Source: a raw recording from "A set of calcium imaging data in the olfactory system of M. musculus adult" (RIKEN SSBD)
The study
In vivo two-photon GCaMP imaging of the adult mouse olfactory system (sensory neuron cell bodies, their axon terminals in glomeruli, and mitral/tufted cells), comparing activity during nasal airflow and during odors at several dilutions.

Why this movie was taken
It is one recording in an octylamine series (dilution 1:100, inferred from the file name) in a living, tracheotomized mouse with artificial sniffing, one cycle per 0.6 s (inferred). GCaMP3 reports calcium in mitral/tufted cells, inferred to be dendrites in glomeruli. Both panels show the same 509 x 509 µm field, 1.99 µm per pixel. Left: gray fluorescence, fixed contrast. Right: dF/F against the mean of 48-53 s, 4 µm blur; black no change, red +30%, yellow +80%, white +150% or more, blue -25%, cyan -50%. 88 frames, 0.429 s apart, 3-frame running mean, cover 39.9-77.3 s of an 81 s recording. Odor timing was not recorded; onset near 55 s (about frame 36) is inferred from sampled trials of the series, and offset is unknown. There is no motion or bleaching correction, and detector offset is not subtracted. Sniffs cannot be resolved; flicker or banding may be aliasing.

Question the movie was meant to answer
Does mitral/tufted cell calcium change around octylamine delivery, and if so where, when and in which direction?

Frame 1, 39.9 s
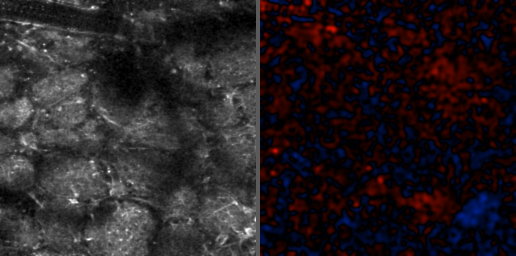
This is the glomerular layer of the olfactory bulb in a living mouse, where sensory axons hand odor information to mitral and tufted cells. From other work, sensory neurons expressing the same receptor converge on the same glomeruli and release glutamate onto the apical dendritic tufts of these cells, while periglomerular and short-axon cells supply inhibition. GCaMP3, probably in those tufts, reports calcium entering through glutamate receptors and voltage-gated channels, so a glomerulus can brighten with excitation or dim when ongoing activity is suppressed. The tufts pack into rounded, finely speckled neuropil about 50 to 130 µm across, separated by darker septa, with a blood vessel shadowing one edge. Bright strands between glomeruli are probably dendrites or other labeled processes.

The experiment asks how octylamine alters this circuit while artificial sniffing already drives air across the epithelium, which can itself excite sensory neurons.

Now, about 15 s before the inferred odor onset, the network is near its reference level but not uniform. One glomerulus sits moderately below its own 48-53 s mean while tissue beside it sits slightly above. Such glomerulus-sized differences suggest local fluctuations in ongoing activity, though small focal drift could contribute. The remaining fine mottling is mostly noise.

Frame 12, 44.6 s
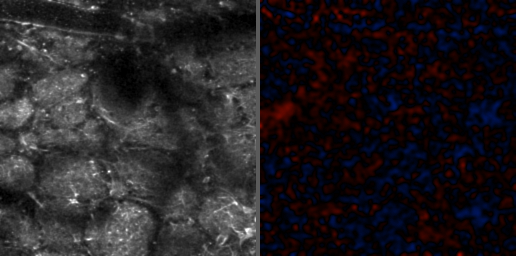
Before any odor is expected, some glomeruli are already fluctuating, probably in time with the artificial sniffs. The large, densely speckled glomerulus stands about 9% above its reference at 40.8 s, partly relaxes, rises to about 8% again around 42.3 s, then fades and sits slightly below reference now. The neighbor that was low at the start recovers, dips again at 41.6 s, recovers and is weakly low once more. A spacing near 1.5 s is what one sniff per 0.6 s would look like when sampled every 0.43 s, so the visible rhythm is probably a strobed image of faster, sniff-locked calcium. A small glomerulus at the opposite side of the field has now risen by about 8%, on its own schedule.

Because the neuropil stays in place and each change fills one glomerulus, focal drift is less likely to explain them all. Mitral/tufted tufts within a glomerulus share receptor input and local excitation, which probably makes them rise and fall together. In other work, nasal airflow alone drives sensory axons in about half of glomeruli and mitral-cell dendrites in more (PMC13116878). A later odor response must exceed this background.

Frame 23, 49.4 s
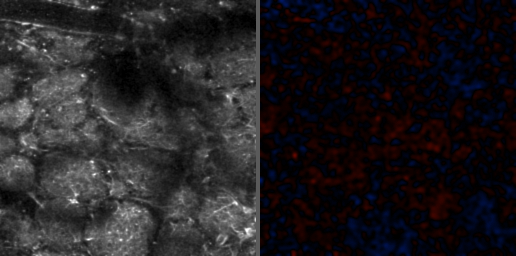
Before the expected odor, the mitral/tufted network keeps fluctuating weakly, and nothing yet resembles a sustained response. The small glomerulus that had risen at 44.6 s is back near reference by 45.5 s. Around 46.8 s the densely speckled glomerulus and several neighbors, including the one near the corner, rise slightly together, while the large glomerulus beside them dips. By 47.6 s that large one has mostly recovered and the speckled one is partly low. Now the speckled and corner glomeruli are both weakly low, while the small one between them is slightly high.

The brief shared rise suggests that input common to several glomeruli, perhaps airflow-driven, adds to their separate fluctuations, although aliased sniffs or slight tissue motion could also produce it. The simultaneous dip could reflect lateral inhibition, but one weak episode cannot show that. The calmer map since 48.5 s is partly expected, because these frames belong to the reference period.

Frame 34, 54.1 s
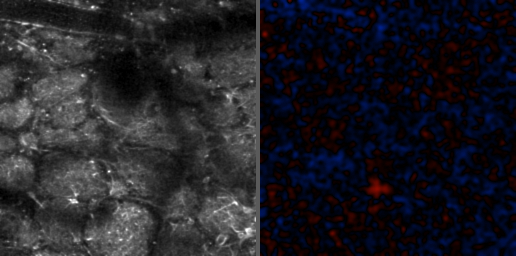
A small patch of labeled tissue wedged between larger glomeruli, just above the densely speckled one, fires a compact burst that is already fading. It starts to rise by 52.8 s, stands out at 53.2 s, peaks near 20% at 53.7 s and has dropped by about a third now, making it the strongest and most compact rise so far. At roughly 34 by 42 µm, it could be a small glomerulus, or a group of tufted-cell processes or somata between glomeruli. Local glutamatergic input probably drives calcium entry there. The same patch had risen weakly near 42 and 47 s, and it stays quiet at this moment in a second octylamine recording of the same field, so a spontaneous or airflow-driven burst is more likely than a first octylamine response.

The large glomerulus beside it dips by about 5% at 53.2 s and partly recovers. Its weak decline was already starting before the patch became clear, so lateral inhibition from the patch is possible but unproven. Earlier, the speckled glomerulus rose slightly at 51.1 s, then dipped at 51.9 s with its small neighbor, continuing the background fluctuations.

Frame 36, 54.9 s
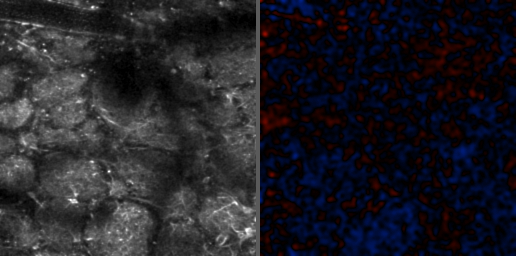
The small patch between the large glomeruli ends its burst, so its calcium rise was a brief transient. It fades to under 10% at 54.5 s and only fragments near reference remain by 54.9 s, as expected if its excitatory drive stopped and calcium was pumped out and unbound from GCaMP3. The rise stood above half its height for little more than a second, about the span of the frame averaging, so the underlying burst could be shorter still. Having ended before the inferred onset, it was more likely a spontaneous or airflow-driven burst than the octylamine response, though odor timing is uncertain.

Two glomeruli now shift in opposite directions: the small bright one at the lateral edge of the field rises by about 4%, while the densely speckled one sinks about 5% below reference. The rise matches swings seen earlier, and the dip is only slightly deeper than previous ones, so neither can yet be called excitation or inhibition by odor. Diffuse weak elevation beyond the shadowed area is similarly ambiguous, and paired changes along the vessel edge suggest slight tissue movement.

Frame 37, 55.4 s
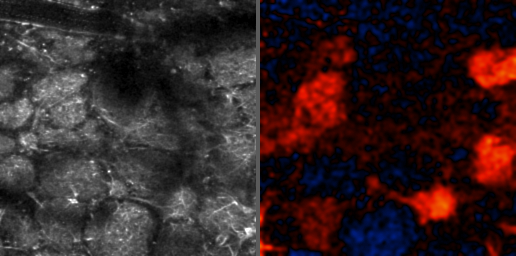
Octylamine has probably reached the epithelium, because a distinct set of glomeruli switches on together within one frame. The small glomerulus beside the densely speckled one rises by about 40%, two near the opposite edge of the field by about 30%, and the paired glomeruli beside the shadowed area by about 20%; the rises together cover far more tissue than any earlier burst. Since each frame averages three, the newest one must be far higher, so the real jump is steep. Sensory axons carrying octylamine-responsive receptors probably release glutamate there, and calcium enters the mitral/tufted tufts. Each rise stops near a glomerular border, as expected for receptor-specific input. A strand leaving the small glomerulus toward the patch that burst earlier rises too, probably a dendrite or another labeled process connected to it.

The densely speckled glomerulus instead stays about 6% low, fairly uniformly. Lateral inhibition or weaker sensory input would fit, but its dip began before the excitation appeared and barely exceeds earlier swings.

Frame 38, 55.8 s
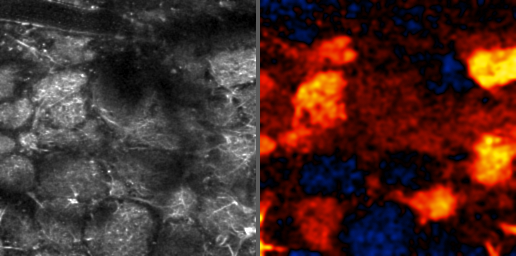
The octylamine-like response is building and recruiting more glomeruli, but at different rates. The two glomeruli near the opposite edge climb to roughly 60-80%, and the upper of the paired glomeruli now outpaces the lower, about 50% against 35%, though both started at about the same level. The glomerulus above the pair strengthens to about 35%, and small ones at the lateral edge strengthen as well. Receptor affinity and local circuitry probably set these different rates as sensory axons keep releasing glutamate and calcium accumulates in mitral/tufted tufts.

The small glomerulus beside the densely speckled one rises only from about 40% to 55%. In a three-frame average a maintained response would have doubled, as the opposite-edge glomeruli do, so its input was probably brief or quickly curbed by inhibition.

The speckled glomerulus stays about 6% low, joined by weaker dips in the large glomerulus nearby and in tissue beside the glomerulus at the far upper edge. Opposite signs in neighboring glomeruli make odor-evoked suppression more plausible, but the dips remain shallow. The diffuse rise of about 10% across the shadowed tissue could be out-of-focus neuropil or a slower responder.

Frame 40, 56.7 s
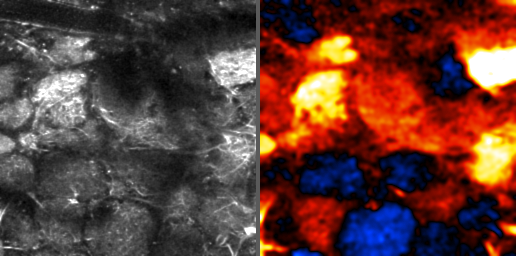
The odor response, probably to octylamine, is splitting into strong excitation and deepening suppression. The glomerulus at the far upper edge reaches or exceeds +150%, the upper of the pair and the glomerulus above it reach about 95-110% and the lower of the pair about 65%, consistent with continuing receptor input and calcium accumulating in mitral/tufted tufts. The tissue under the shadow now forms a large rounded domain at roughly 35-40%, with a sharp lower border and brightening strands, so it probably contains a responsive glomerulus or dendrites.

The small glomerulus beside the speckled one holds near 60% through 56.2 s, then collapses to about 20%. With three-frame averaging, a plateau and abrupt drop imply a burst dominated by one frame, probably ended by inhibition or fading input.

The speckled glomerulus sinks to about -17%, well beyond its earlier swings, while two neighbors deepen to about -6% and another near the corner joins. Suppression of ongoing activity by odor is now likely. Periglomerular and short-axon circuits could cause it, but so could reduced sensory drive: in other work, suppressive calcium responses in these cells nearly always came with less glutamate arriving in the same glomerulus (PMC8059884).

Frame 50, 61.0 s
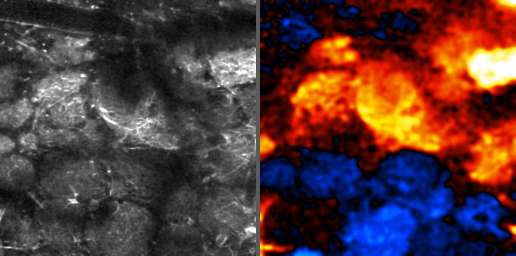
The odor response is reorganizing: fast responders fade while slow ones take over. The far-upper-edge glomerulus is the exception, holding near or above +150% until about 59 s and still near 140% now. The upper of the pair and the glomerulus near the opposite edge fall gradually from about 110% to 55%, and the lower of the pair from about 65% to 30%, probably through receptor adaptation, reduced transmitter release or growing inhibition.

The domain under the shadow instead climbs from about 35% to 60-70%, its strands and sharp lower border standing out, which strengthens the case for a responsive glomerulus. Tissue beside the strongest responder starts at or below reference, recovers by 58.0 s and reaches about 45-50% by 61.0 s. Weaker receptor affinity, slow odor build-up or release from inhibition could explain such delays. In other work, glutamate arriving in different glomeruli can itself be transient, prolonged or slowly facilitating for one odorant (PMC8059884).

The small glomerulus that fired only at onset crosses reference near 57.1 s and is now about 20% low. It joins a nearly continuous suppressed territory that reaches about -24% in the speckled glomerulus. Lasting over four seconds, this now looks like maintained suppression, probably of airflow-driven activity.

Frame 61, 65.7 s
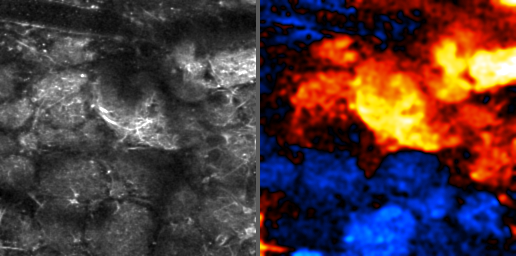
The odor response keeps handing over from early to late responders, so the active set of mitral/tufted tufts now differs from the one at onset. The upper of the pair and the glomerulus near the opposite edge decline to roughly 35-40%, the lower of the pair to about 20%, and the strongest responder slips to near 125%. The domain under the shadow climbs from about 60-70% to 80-90%, the tissue beside the strongest responder from about 50% to 80%, and a small glomerulus below the strongest responder from about 10% to 35%. These opposing trends argue against a simple end of odor or bleaching; lingering odorant with receptor-specific adaptation, or circuit inhibition, would fit.

The weak rhythm near 1.5 s that marked the speckled glomerulus before odor is now nearly absent there and rides on the excited glomeruli instead. If it is the strobed sniff cycle, odor drive has become sniff-locked while the suppressed glomeruli have lost their airflow-driven activity.

A small glomerulus cut by the lateral edge falls from about 60% to near reference by 64.0 s, then to about -8%, so its excitation has given way to weak suppression. The speckled glomerulus holds near -26%, suggesting a plateau. Neighboring tissue that was near reference drifts weakly negative, which could be spreading suppression, bleaching or slight focal drift.

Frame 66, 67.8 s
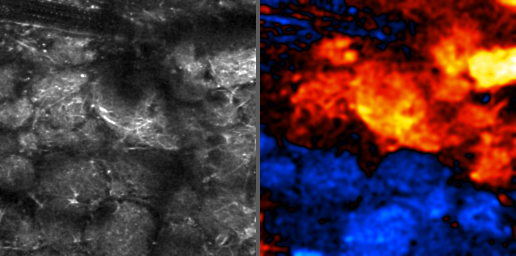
Excitation is now failing across the active glomeruli, so the odor drive to these mitral/tufted tufts may be ending. Through 67.0 s the response barely moves, with the domain under the shadow at about 75-85%. That domain then slips at 67.4 s and falls to roughly 50-60% by 67.8 s, while the tissue beside the strongest responder drops from about 80% to 55%. The strongest responder also weakens, and the early paired glomeruli begin to slip, the upper one from about 38% to 31%.

A shared, rapid drop in late responders that had been climbing or flat fits a loss of sensory input, perhaps odor offset, better than gradual adaptation, with the three-frame mean blurring a steeper fall. Inhibition arriving at all these sites is an alternative. Overall dimming would also pull the suppressed glomeruli further down, which does not happen.

The small glomerulus below the strongest responder is the exception, holding at about 35-40% while its neighbors fall.

The speckled glomerulus stays near -25% and its neighbors remain low, so suppression is outlasting the start of this decline, perhaps because inhibition relaxes slowly or some odor remains.

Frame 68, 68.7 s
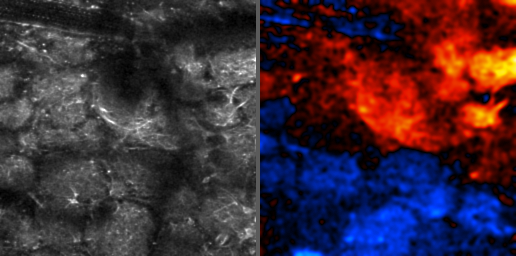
Calcium drops sharply across most excited glomeruli, early and late responders alike, which makes loss of sensory input, probably odor offset, the leading explanation. The early paired glomeruli and the one above them, just over 20-40% a second earlier, fall to about 6-14%. The strongest responder drops from above 100% to roughly 60%, and the domain under the shadow to about 30%. Calcium clearance and GCaMP3 unbinding, plus frame averaging, probably slow the visible fall.

One small glomerulus below the strongest responder does the opposite, climbing from about 40% to 60% as a branched process leaving it, probably a dendrite, brightens too. It had already been building before the drop, so this is an acceleration of a slow response. Release from inhibition at odor offset could cause it, as could continued input from lingering odor.

The speckled glomerulus has eased slightly from -26% to about -21% while its neighbors stay low, and small glomeruli at the lateral edge lie below reference. Suppression therefore outlasts much of the excitation but may be starting to lift. Lingering inhibition or weakened airflow-driven input could explain its slow release.

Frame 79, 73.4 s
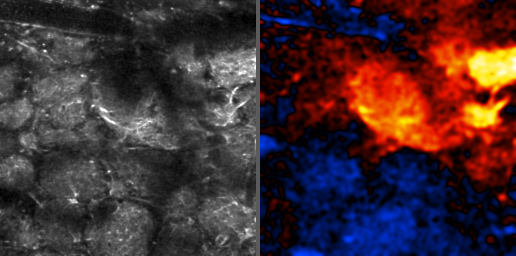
The excited mitral/tufted tufts are rebounding selectively while suppression relaxes. The domain under the shadow recovers from about 30% to 45-50% by 70.0 s, then holds. The strongest responder bottoms near 55% at 69.1 s and climbs back to about 100%, and the small glomerulus below it reaches about 90% by 72.6 s, with its process still bright. The tissue beside the strongest responder recovers only briefly, to about 50%, and then declines again.

The early paired glomeruli stay within about 10% of reference, with the lower one and the glomerulus near the opposite edge just beginning to creep up, so odor has not simply restarted the onset pattern. An off-response after odor removal, with inhibition lifting, is possible; octylamine lingering on the epithelium could also sustain selected inputs.

The speckled glomerulus eases from about -21% to -14%, and the corner glomerulus and the small one between them nearly reach reference, while the large glomerulus hardly changes. This uneven recovery fits fading inhibition or returning sensory drive, and argues against bleaching as the cause of the dimming, though focal drift could contribute.

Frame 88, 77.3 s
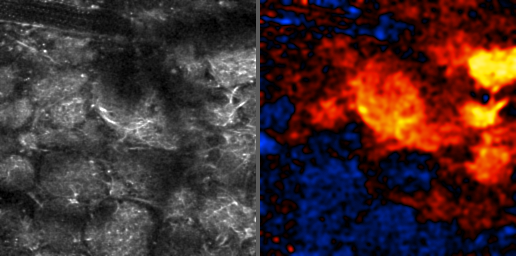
The mitral/tufted network is still reorganizing more than 20 s after the inferred onset: early responders become active again while suppression keeps lifting. The glomerulus near the opposite edge, which responded strongly at onset and then fell almost to reference, climbs steadily from about 16% to 40%, and the lower of the early pair returns to about 20-27%. Late responders diverge: the domain under the shadow holds near 45-50% and the small late glomerulus stays near 80%, but the tissue beside the strongest responder fades from about 30-40% to 12-27%, and the strongest responder eases to about 85%.

The speckled glomerulus recovers from about -14% to -7%, mostly after 76.0 s, and the tissue around the corner glomerulus moves from weakly low to about 7-14% above reference. Such an overshoot fits rebound after inhibition or returning airflow-driven input; residual octylamine or slow focal drift could contribute. Other glomeruli stay low, including those at the lateral edge, so suppression fades locally rather than everywhere at once.

Overall, calcium changed in both directions around the inferred delivery, with glomerulus-specific timing, and has not returned to baseline.

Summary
Mitral and tufted cells receive glutamate from receptor-matched sensory axons in each glomerulus, while local interneurons inhibit them. GCaMP3 here shows how that balance shifted. From 39.9 to 55 s, single glomeruli fluctuated by a few percent, the speckled and corner ones at the rhythm expected from strobed sniffs, and one small patch burst briefly, peaking at 53.7 s. At 55.4 s a set of glomeruli switched on together. By 56.7 s the strongest reached +150% or more while the speckled glomerulus sank to about -17%. Early responders then declined as the domain under the shadow and tissue beside the strongest responder rose until about 66-67 s, and suppression spread, reaching about -27% in the speckled glomerulus. Excitation dropped sharply at 67.4-69 s, perhaps at odor offset, then returned selectively, with a small late glomerulus reaching about 90% by 72.6 s. By 77.3 s suppression had partly lifted and one strong early responder was returning.

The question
Largely answered for where, when and direction. Calcium changes abruptly near the inferred delivery, in both directions and glomerulus by glomerulus. Compared with 39.9 and 54.1 s, the frames at 55.4-56.7 s show bordered excitation far larger than the background fluctuations, with suppression in neighbors. By 67.8 s the suppression forms a broad territory, and at 77.3 s both signs persist in an altered pattern. A second octylamine recording of the same field repeats the onset, handover, suppression, drop and late rise almost exactly, while its earlier patch activity differs, so the response is locked to the trial and not a chance event. Attribution to octylamine is still probable, not proven, because valve timing and a blank are missing. The offset remains a guess. Percentages are approximate because detector offset was not subtracted. The tissue shifted sideways by less than a micrometer and the dimming reversed, so bleaching is unlikely to explain it, but slight focal drift cannot be excluded.

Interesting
1. Active glomeruli hand over during the response. Tissue beside the strongest responder reverses from just below reference at 56.7 s to 70-85% by 65.7 s. Different receptor affinities, adaptation or release from inhibition could explain this, and glutamate input alone can vary this way between glomeruli (PMC8059884). The reversal is clear and repeats; its cause is uncertain. Imaging sensory terminals and mitral/tufted tufts together would separate input from circuit effects.

2. Suppressed glomeruli form a nearly continuous territory by 67.8 s, and one beside the speckled glomerulus fires briefly at onset before joining it. The speckled and corner glomeruli lose their apparent sniff rhythm while suppressed and regain part of it late, which favors loss of airflow-driven activity. Lateral inhibition or reduced glutamate release could cause that loss, and earlier work favors reduced glutamate (PMC8059884). I am confident in the territory, moderately in the lost rhythm because sniffs are aliased. Faster imaging, stopping airflow and blocking GABA receptors would test it.

3. A small glomerulus and its branched process respond briefly at onset, build slowly from about 61 s, then accelerate at the 68 s drop and stay strong at 77.3 s. A slow odor response released from inhibition, or lingering odor, fits better than a pure off-response. The time course is clear and repeats; the mechanism is tentative. Varying odor duration, with recorded valve timing and measured odor concentration, would decide.

